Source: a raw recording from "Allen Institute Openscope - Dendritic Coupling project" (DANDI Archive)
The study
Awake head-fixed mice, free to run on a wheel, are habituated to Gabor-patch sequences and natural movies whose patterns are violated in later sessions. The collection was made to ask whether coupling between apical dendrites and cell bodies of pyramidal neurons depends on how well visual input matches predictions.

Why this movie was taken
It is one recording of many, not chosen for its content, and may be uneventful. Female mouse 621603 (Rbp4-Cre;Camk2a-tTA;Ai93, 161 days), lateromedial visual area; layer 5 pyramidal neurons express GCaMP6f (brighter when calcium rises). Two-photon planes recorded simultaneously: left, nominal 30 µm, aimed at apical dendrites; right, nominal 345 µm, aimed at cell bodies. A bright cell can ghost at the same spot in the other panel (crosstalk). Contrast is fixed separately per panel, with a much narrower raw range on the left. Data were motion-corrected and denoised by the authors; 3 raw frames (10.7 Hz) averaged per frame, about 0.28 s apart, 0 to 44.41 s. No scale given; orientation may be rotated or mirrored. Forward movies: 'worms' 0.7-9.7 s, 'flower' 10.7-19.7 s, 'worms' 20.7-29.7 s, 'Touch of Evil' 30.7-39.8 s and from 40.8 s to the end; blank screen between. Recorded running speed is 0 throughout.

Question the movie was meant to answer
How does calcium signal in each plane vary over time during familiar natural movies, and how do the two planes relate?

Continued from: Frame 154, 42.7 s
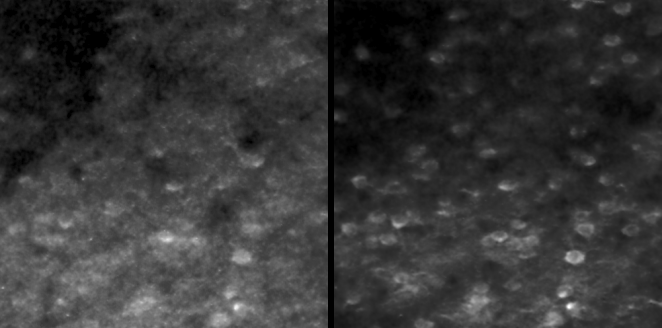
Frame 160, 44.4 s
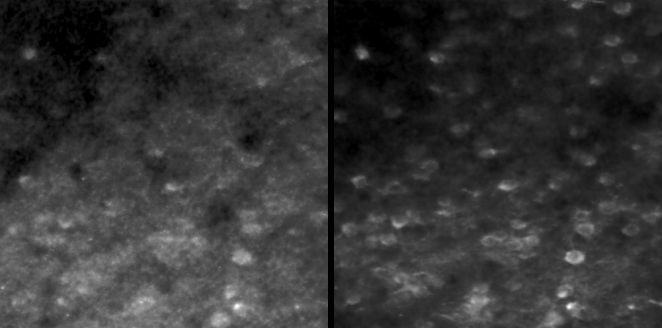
Layer 5 activity ends the recording sparse, with one new bout standing out while the earlier ones finish. A soma in the dim corner is faint at 43.0 s, rises steeply by 43.3 s, peaks around 43.6-43.9 s and eases by 44.4 s, probably a short spike burst followed by calcium clearance. A dim-region soma also brightened at about this point in the first showing, near 33.5 s, but that was a different cell, which stays dim now, so there is no repeated response here. A small cell near the deep edge brightens by 44.4 s, while the central cluster returns to faint rings.

The dim-corner spot appears superficially with its soma, and the dark-gap spot keeps fading, again favouring crosstalk. The thin process beside it, plausibly tuft, persists faintly, and the neuropil stays low. Across the recording, somata fired in brief bouts, many staggered but some in groups that returned at similar delays into different movies. Crosstalk explains most of the apparent match of spots between planes, and the weak common changes in neuropil cannot be assigned to particular cells, so dendrite-soma coupling remains unresolved.

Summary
Layer 5 pyramidal neurons integrate input near the soma with input to a superficial tuft. Spikes and dendritic events both admit calcium, which GCaMP6f reports with a lag. Here, deep somata fired in brief bouts: most rose within about half a second, then dimmed over one to a few seconds as firing slowed and calcium was cleared. Many bouts were staggered, but some cells fired together. A central soma and the soma beside the superficial dark gap shared bouts at 1.4-1.7, 7.5-11.5, 17.6-21 and 38-41.6 s. A different central soma fired at 3.4 s. Two touching central somata were bright together at 20.9-21.5 s but started and recovered separately. Broader recruitment came near 7.5 and 26.5 s, with sparse stretches near 6.7, 13.4-14.0 and 23.5 s. Several strong bouts began in blanks or before movie boundaries (9.8, 20.1, 30.2, 39.7 s), so movie onset did not start them. One round soma stayed bright throughout, probably from high expression or resting calcium. The superficial neuropil changed only weakly, but it rose and fell with the deep neuropil, for example at 20.7, 26.5 and 38.0 s. By 44.4 s the central somata were faint rings and one dim-corner soma was recovering.

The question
The movie answers this partly. Deep signals are sparse and cell-specific, yet not independent of the movie cycle: across showings, cells were active at similar delays after onset more than chance alignment predicts (mean correlation 0.19; 95% of shuffles below 0.10). The match was no better between the two "worms" showings (0.16) than between "worms" and "flower" (0.27-0.33), and absent between the second "worms" and "Touch of Evil". So it may follow time since onset or a slow internal rhythm rather than picture content; four showings cannot separate these.

How dendrites relate to somata is not resolved. Most strong superficial flashes repeat deep somata in position, time and even shape, better explained by crosstalk. The neuropil's common changes are about three times larger than the somatic ghosts' leakage predicts, so part may be real shared activity, though scattered light or a common imaging change is possible. A few strands without clear deep counterparts (20.9-21.5, 34.4, 38.5-41.3 s) are plausibly tuft, but none can be traced to a soma.

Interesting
1. A timed sequence across different movies. One ring-shaped soma fired at 5.0, 15.1, 25.1 and 34.9 s, 4.2-4.4 s into each of four showings of three movies. A dim-region and a tapered central soma followed at 5.6, 25.7 and 35.2 s, but not in "flower". Elapsed-time coding, habituated expectation or a 10 s network rhythm could explain it. Confidence: high for the repeat, low for the cause. Test: vary movie and blank durations, and record with a steady blank screen.

2. Neighbours apart, distant cells together. The touching central pair differed in onset and decay (20.1-22.9 s), while the central and dark-gap somata, well separated, were strongly correlated (r about 0.8). Shared input may depend on connections more than distance; co-active ensembles are known in mouse visual cortex during both spontaneous and evoked activity (PMC8376248). Confidence: high for timing, low for cause. Test: paired recordings with calcium imaging.

3. Isolated superficial events. A curved strand brightened from 19.6 s, its tip flaring at 20.9 s, and dimmed by 22.1 s; another tip flared at 41.1 s. Each could be a branch-specific dendritic spike or localized synaptic input, but in primary visual cortex branch-specific tuft events were rare and small, and almost all tuft events also appeared at the soma (PMC6974354). The parent cell may simply lie outside this view. Confidence: low. Test: remove crosstalk, trace sparsely labelled neurons through depth, and block NMDA receptors locally.

